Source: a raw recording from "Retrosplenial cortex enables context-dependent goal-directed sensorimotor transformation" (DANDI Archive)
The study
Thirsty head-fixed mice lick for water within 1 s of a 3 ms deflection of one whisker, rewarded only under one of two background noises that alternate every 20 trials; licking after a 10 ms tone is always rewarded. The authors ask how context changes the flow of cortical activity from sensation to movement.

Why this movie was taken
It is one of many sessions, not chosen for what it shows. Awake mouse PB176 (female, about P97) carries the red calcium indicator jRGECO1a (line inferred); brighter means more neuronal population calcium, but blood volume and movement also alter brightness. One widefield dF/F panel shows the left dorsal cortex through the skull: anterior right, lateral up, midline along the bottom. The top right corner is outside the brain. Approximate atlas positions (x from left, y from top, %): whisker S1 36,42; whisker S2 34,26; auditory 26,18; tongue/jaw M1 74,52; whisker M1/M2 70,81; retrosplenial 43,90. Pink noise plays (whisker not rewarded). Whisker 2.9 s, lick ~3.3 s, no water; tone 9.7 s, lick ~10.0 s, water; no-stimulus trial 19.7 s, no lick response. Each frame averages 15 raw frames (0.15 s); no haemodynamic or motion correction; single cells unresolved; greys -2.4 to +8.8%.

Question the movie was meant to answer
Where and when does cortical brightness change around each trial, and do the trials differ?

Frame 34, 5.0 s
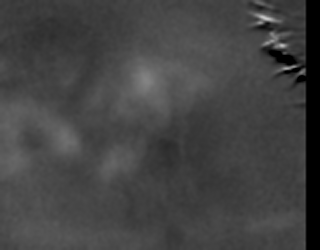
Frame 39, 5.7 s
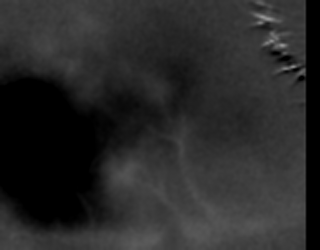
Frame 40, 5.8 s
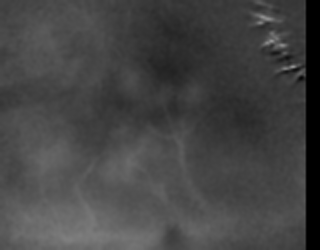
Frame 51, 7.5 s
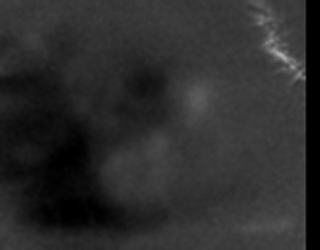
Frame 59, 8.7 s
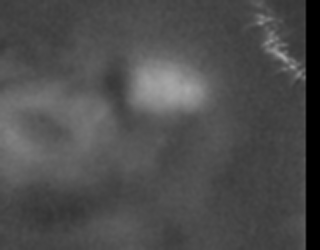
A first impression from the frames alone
Sharply bounded local silences in awake cortex, two at once, with reactivation as a ring. Seen: posterior cortex lies below the display floor at 5.7 s and is back near its surroundings at 5.8 s. At 8.4 s a nearly round posterior disc and a separate orofacial pocket are dark together, with active cortex between them. At 8.7 s the posterior site is a bright ring around a dim centre, and notes report the centre filling around 9.0 s. A similar posterior disc recurs at 17.9 s. Established: down-states are best known from sleep and anaesthesia, but local off-periods occur in awake animals. Inference: cortical domains may fall silent separately and be re-excited from their rims inward. Recovery within a frame is too fast for blood volume. Clipping at the floor exaggerates edge sharpness and hides depth.

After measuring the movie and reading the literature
Visual cortex dims locally in waking mice
In short clips from four awake mice, millimetre-sized patches of cortex, often at a probable visual site, dimmed briefly while neighbouring areas did not; in one clear case the patch brightened again at its edge before its centre, but this was not shown to be a rule or a true silence of neurons.

Two needed tests cannot be run here: spiking inside a disc, and a calcium-independent channel in the same animal. A third, whether rim-first recovery is general, came out against the claim: rings followed 2 of 102 dark discs, both in one mouse, while 2 of 93 bright discs gave the inverse.

What is seen holds. At 8.25-8.4 s a posterior patch about 1.9 mm wide and a separate orofacial patch are dark together, with cortex between them near baseline. The posterior disc shrinks at 8.55 s, is dim inside a brighter, uneven rim at 8.7 s (1.7% against up to 2.3%, surround 1.2%) and is brightest at its centre at 9.0 s. The orofacial patch recovers without a ring.

Local dark patches occur in 5 of 5 jRGECO1a clips (4 mice) and 0 of 1 tdTomato clip, where an inserted disc is found; played backwards, the control gave one. Control brightness varies strongly but nearly uniformly, leaving local posterior variation of 0.43% against 1.1-1.7%. A calcium origin is therefore likely, not proven. Speed is not the reason: the control also moves by up to 2.5% in one frame. The posterior site is visual by atlas geometry only.

Silence is not shown. Bright patches are nearly as common as dark ones and of similar size, and there is no clear second state, although clipping limits that test. The simplest reading is that areas wax and wane partly independently. Joint posterior-orofacial dips slightly exceed chance (11 frames against about 8). The 5.7 s event belongs to an alternation (-2.4, +1.7, -1.1, +2.3%).

Could processing have produced it? Clipping flattens and sharpens the dark discs, but the ring frame is unclipped. Averaging 0.15 s can alias a faster rhythm and blend stages of recovery, and subtraction of each pixel's 25th percentile sets what counts as dark; neither was tested on raw data. Each clip is 30 s of a long session. The main event is only partly explained by one shape fading and another growing (R2 0.42-0.52), so inward spread there remains possible. Across 29 posterior dips the centre lagged the rim by a median 12 ms (p=0.053), too small for this frame rate. Links to lick timing differed between mice.

Nearest opened paper: PMC10015011, local sinks with slow phase speeds near 3 mm/s in awake mouse voltage imaging. PMC7758730 covers 3-6 Hz widefield fluctuations in task mice. What is left is a calcium example of discrete discs and one ring. The source paper passages read do not report it.

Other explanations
(a) True local OFF/down-states: about 15%. FOR: deep, local, up to about 2 mm, with a strong orofacial rebound (+6%). AGAINST: similar bright and dark counts, no clear second state; low dF/F under a clip-specific 25th percentile is not silence. (b) Faster rhythm aliased by 0.15 s averaging: may contribute at 5.5-6.3 s, where the sign flips between frames. AGAINST as a general cause: only 2-8% of posterior power is above 2 Hz as sampled, but averaging suppresses such a rhythm, so not decisive. (c) Blood volume or motion: about 10% for the discs as a whole. AGAINST: the control's changes are nearly hemisphere-wide. FOR or cautionary: speed alone does not exclude it, because the control's posterior patch also changes by up to +2.3 and -2.5% in one frame (jRGECO1a +3.1 to +4.0, -2.6 to -4.2%); one control mouse only; vessel outlines in frames 38-42 show some such signal superimposed. (d) Display clipping: makes the flat interior and exaggerates the edge; it cannot make the ring, since the 8.7 s frame is unclipped and so is the shrunken posterior disc at 8.55 s. (e) Re-excitation from one neighbour, or a bright patch overlapping a fading disc, looking like a ring: quite possible; simple two-pattern fits explain about half. (f) Sleepiness: untested; the mouse licked to the tone at 10.0 s, 1.3 s after the ring.

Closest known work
Nearest: PMC10015011 (passages opened), voltage imaging; wakefulness has more local sources, sinks and saddles, with slow local phase speed peaking near 3 mm/s. A sink contracting to a point is the nearest published form of the ring-to-centre event (ours about 0.6 mm in 0.15 s, roughly 4 mm/s, inferred from two frames). Left as new: a calcium view, in task mice, of discrete dark discs and one ring-then-centre recovery. PMC7758730 (opened): widefield GCaMP in task mice; 3-6 Hz fluctuations vary with engagement; up to 81% of that V1 signal reflects local spiking by muscimol. Same: awake task, low-frequency cortical fluctuation. Differs: finds engagement-related power change mainly global, haemodynamic correction, no discs or rings in the passages read. PMC12894671 (opened): spontaneous about 0.5 s bouts of 5 Hz voltage oscillation in V1 with whole-population hyperpolarisation. Differs: voltage, faster, coupled to RSC. PMC9722264 (opened): says slow-wave activity with silent periods can be local and can occur in awake rest. PMC5883328 (opened): arousal affects voltage in V1 differently from LM and S1. PMC11136495 (opened): arousal-suppressed cells. PMC12632314 (abstract only): OFF periods induced optogenetically in awake mice.

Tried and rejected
Ring detector: main event plus 1 further dark ring of 102; sign-flipped 2 of 93, time-reversed dark 0 of 98 (22, 12, 17, 28, 19 endings), so rings cannot be told from chance as a class. The inserted control disc tests disc finding, not ring finding; the ring detector's only positive case is the main event itself. First run of that test returned nothing, probably a time-out, and was rerun at half resolution. The event list of a check was truncated and included edge-touching centres; replaced by a check. A check stopped with an error on its last comparison (recovery against onset), so that is missing; onset alone shows no core-rim order (7 against 7, p=0.92). Quiescence link not supported: in PB176 posterior dips avoid my hand-set lick windows (2 of 31 lick frames against 25 of 169; PB176b 1 of 38 against 15 of 162), but PB185 (8 of 38 against 17 of 162) and PB187 (17 of 37 against 12 of 163) go the other way. The first detector was rejected: it flagged fixed dark spots such as the midline spot at 54,94%, and some dark area in 191 of 200 tdTomato frames, because it did not remove each pixel's median. Local frame-to-frame changes over the whole mask are also large in tdTomato (99.8% range -2.72 to +2.13%), probably including the flickering edge. Last literature search refused for quota. No further test was run after the first submission, because the call allowance was nearly spent.

